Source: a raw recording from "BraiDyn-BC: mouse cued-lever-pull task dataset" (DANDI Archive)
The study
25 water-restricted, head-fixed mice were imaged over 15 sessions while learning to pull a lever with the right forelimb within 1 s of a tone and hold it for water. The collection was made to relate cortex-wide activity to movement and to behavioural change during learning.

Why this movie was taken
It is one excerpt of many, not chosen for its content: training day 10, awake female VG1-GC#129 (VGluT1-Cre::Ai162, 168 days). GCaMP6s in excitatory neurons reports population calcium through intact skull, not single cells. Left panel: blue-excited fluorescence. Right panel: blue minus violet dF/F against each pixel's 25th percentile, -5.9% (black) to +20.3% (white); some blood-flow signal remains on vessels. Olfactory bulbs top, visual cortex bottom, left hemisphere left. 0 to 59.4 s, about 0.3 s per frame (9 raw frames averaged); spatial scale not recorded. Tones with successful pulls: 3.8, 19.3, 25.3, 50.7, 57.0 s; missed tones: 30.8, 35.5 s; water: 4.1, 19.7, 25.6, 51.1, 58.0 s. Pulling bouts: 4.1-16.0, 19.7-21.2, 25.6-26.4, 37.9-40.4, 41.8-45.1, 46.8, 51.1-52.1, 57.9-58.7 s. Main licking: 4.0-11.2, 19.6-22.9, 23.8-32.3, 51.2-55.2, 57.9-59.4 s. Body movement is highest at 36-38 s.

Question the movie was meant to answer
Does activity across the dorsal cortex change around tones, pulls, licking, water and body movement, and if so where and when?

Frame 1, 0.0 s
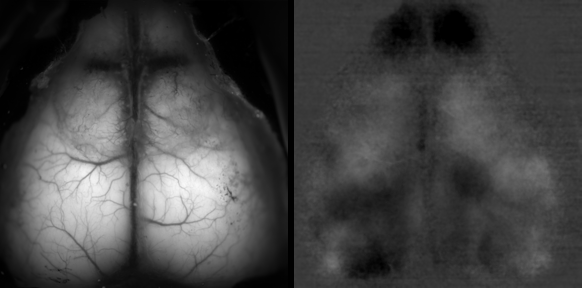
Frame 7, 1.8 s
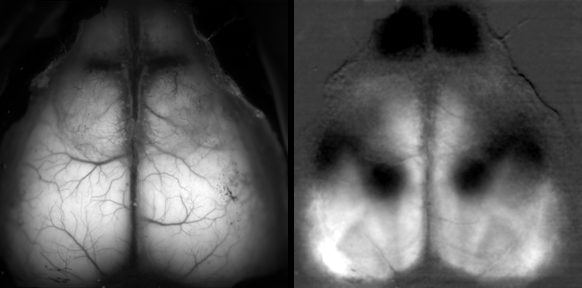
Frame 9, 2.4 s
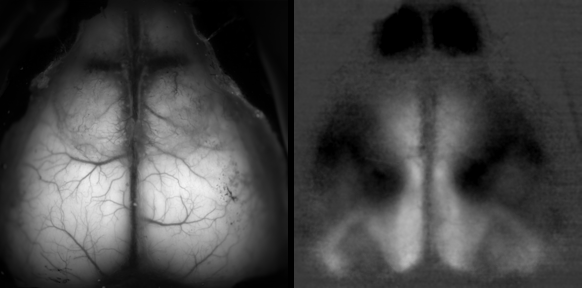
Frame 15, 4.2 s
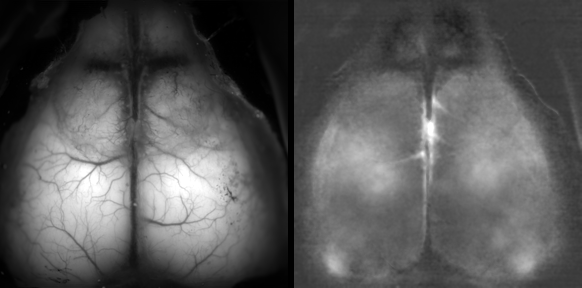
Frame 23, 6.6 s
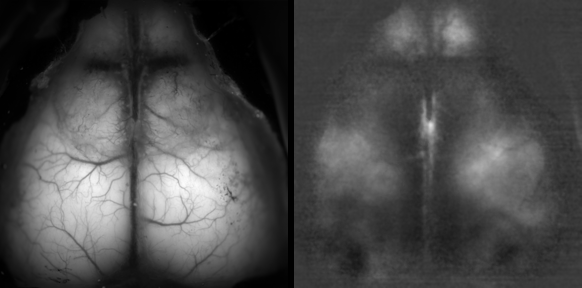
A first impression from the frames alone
A nearly identical posterior-midline surge switches on within one averaged frame, once in stillness and once at pull onset. Seen: between 1.5 and 1.8 s visual, retrosplenial and medial frontal populations jump to 10-20% while a medial and lateral somatosensory band stays low. The notes record the same map at 57.9 s, strongest at the same left posterolateral edge and mostly gone by 58.5 s. At 57.6 s the sheet was nearly the reverse: lateral frontal high, somatosensory and part of visual cortex low. Inference: a stereotyped network event, a visual or eye-movement input, or a switch between posterior-midline and lateral frontal modes. GCaMP6s normally decays slowly, so a collapse within about 0.6 s calls for caution about haemodynamic correction or stray light.

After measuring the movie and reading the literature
Back-and-midline cortex flares when mice hold still
In one recording of a mouse sitting still in the dark, the visual and midline cortex on both sides brightened within about a third of a second while body-sensation cortex stayed dark, and in all five awake recordings examined (four mice) this pattern was weaker when the mouse moved.

What could not be tested comes first. There were no full-rate blue and violet traces, no eye or pupil video for this session, no EEG and no GFP control. And one test came out against the first reader: the map recurs above covariance-matched surrogates in only 2 of 5 awake clips. A uniquely stereotyped event is therefore not supported.

What is seen is one striking event. Between 1.5 and 1.8 s, in a very still mouse, visual, retrosplenial and medial frontal cortex on both sides rise to 11-20% while hindlimb and barrel cortex stay dark. It is the largest posterior jump of the minute (+13.6% against a median step of 0.8%), although it begins a frame earlier. A second pulse follows at 2.7-3.0 s with nearly the same map. Visual cortex drops between pulses; retrosplenial and medial frontal cortex stay raised.

The signal is in raw blue fluorescence. Implied violet does not rise with it and falls about a second later, as blood inflow would predict; off-brain pixels do not follow. Subtraction enlarges the second pulse. Falls of similar speed occur in all four other awake clips but not under anaesthesia. Averaging nine frames may sharpen the onset and hide a faster rhythm, but cannot make the map.

The 57.9 s repeat is similar (r = 0.76) yet half as large, left-sided (symmetry 0.35 against 0.92) and at pull onset; the map before it is only weakly opposite (r = -0.28).

Across clips the pattern is one pole of the main still-versus-moving axis (|cos| with PC1 0.78-0.88). Its strength falls with body load in 5 of 5 awake clips (r -0.50 to -0.89) and is lower in pulls in 5 of 5. Of 48 abrupt posterior steps in awake clips, 25 match the map, and 4 of those 25 fall in pulls, where about 9 were expected. Against specificity, 8 of 12 steps match under anaesthesia, though small, and in two mice most abrupt steps have other maps.

I hold at 65% that the event is a spontaneous, large activation along this axis. Its cause is untested: eye movement or drowsiness could underlie it. Visual input is unlikely in darkness with shielded eyes, and epileptiform events usually favour anterolateral cortex.

The nearest paper opened shows medial and visual networks most activated around hippocampal ripples (PMC7096182); awake ripples instead show retrosplenial voltage deactivation. The source paper groups retrosplenial and visual traces with the pupil. What is left as new is one paired pulse in a waiting mouse, which makes this an ordinary axis with an unusually large excursion.

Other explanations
1. Stray light or correction artefact (about 5%). Against: off-brain 0.2%, area-shaped, in raw blue, violet not rising. For: correction enlarges the second pulse; violet only implied.
2. Visual input (about 5%). Against: darkness, light shield, sealed gaps; medial frontal cortex included. No light record examined.
3. Eye movement, blink or eye opening (about 12%). Untestable: no behavioural video this session. Posterolateral visual spots in frames 4-6 are compatible.
4. Drowsiness, slow wave or fast (about 5 Hz) bout: a subtype of the favoured account, about 15 of its 65 points. For: double pulse, very still, olfactory bulb low (r bulb v template -0.56, -0.82, -0.31, -0.62, -0.44; negative in 5 of 5 awake, +0.26 anaesthetised). Against: successful pull to the 3.8 s tone. No EEG; 3.3 frames/s cannot resolve it.
5. Epileptiform event known in some GCaMP6 lines (about 5%). For: brief, large, bilateral, 0.9 s spacing. Against: those favour anterolateral cortex and are usually small in visual cortex (PMC5604087); the data paper reports none (Fig. S2 text). A prominence-width test at full rate was not possible.
6. Switch with a lateral frontal mode (about 8%). For: frame 193 has high lateral frontal, low somatosensory signal. Against: r with frame 7 only -0.28; movement maps reach about -0.85.

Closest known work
Nearest opened: PMC7096182 (passages). Mouse neocortex voltage/glutamate imaging around hippocampal ripples; medial (retrosplenial, parietal) and visual subnetworks more activated than somatomotor. Same grouping; differs in ripple trigger and in state (called sleep results by PMC9876570), no task. Left as new here: only one large paired pulse in a waiting, awake task mouse.
PMC9876570 (opened, passages): awake motionless mice; retrosplenial voltage falls around ripples, glutamate rises broadly. Same state; sign or pattern differs, so an awake-ripple account is not supported.
PMC12894671 (opened, passages): spontaneous 5-Hz bouts (median 480 ms, after 5-HT2A agonist) in V1 and retrosplenial cortex of awake mice. Same two areas; faster rhythm, oscillations detected only there.
PMC5883328 (opened, passages): running depolarises then hyperpolarises V1, hyperpolarises barrel cortex. Related; opposite sign for somatosensory.
PMC11209646 (opened, passages): arousal correlates most with medial limb somatosensory cortex, but V1 and medial frontal also positive.
PMC10986998 (opened, passages): limb somatosensory areas best separate rest from movement. Same axis, opposite pole.
PMC9671502 (opened, passages): pre-pull dynamics after a 3 s lockout; no such surge in passages.
PMC5604087 (opened, passages): epileptiform events, different map.
PMC4791429 (search abstract only): ripples and default mode network.

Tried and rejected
Stray light, correction artefact, bulk brightness: disfavoured by blue, implied violet and off-brain pixels. 'Too fast for GCaMP6s': comparable falls in 4 of 4 other awake clips, not in the anaesthetised one. 'Nearly identical' recurrence: rejected on symmetry, amplitude, duration. Special stereotyped event: covariance-matched surrogates reach r>0.7 in 6-15% of draws and observed rates exceed them in 2 of 5 awake clips; peak r 0.84-0.89 is near the 99th percentile of single draws (0.82-0.88), unremarkable over 199 frames. Tone preparation: amplitude in the 1.5 s before tones exceeds other non-pull time in 3 of 5 awake clips, not in 2.

Averaging and excerpting: nine-frame averaging could turn a short ramp into a one-frame switch, and the 0.9 s pulse spacing could be an alias of a faster rhythm, though 0.3 s averaging weakens 3-5 Hz strongly. Clips with tones start about 3.8 s before a tone, so their openings oversample enforced lever stillness. The 25th-percentile baseline is from this clip; black clipping hides how low somatosensory cortex went. None of these would create the map itself in raw blue.

Other limits: load in 2 s bins; 8-bit display data; cross-mouse alignment approximate (midline shift); four mice in all.

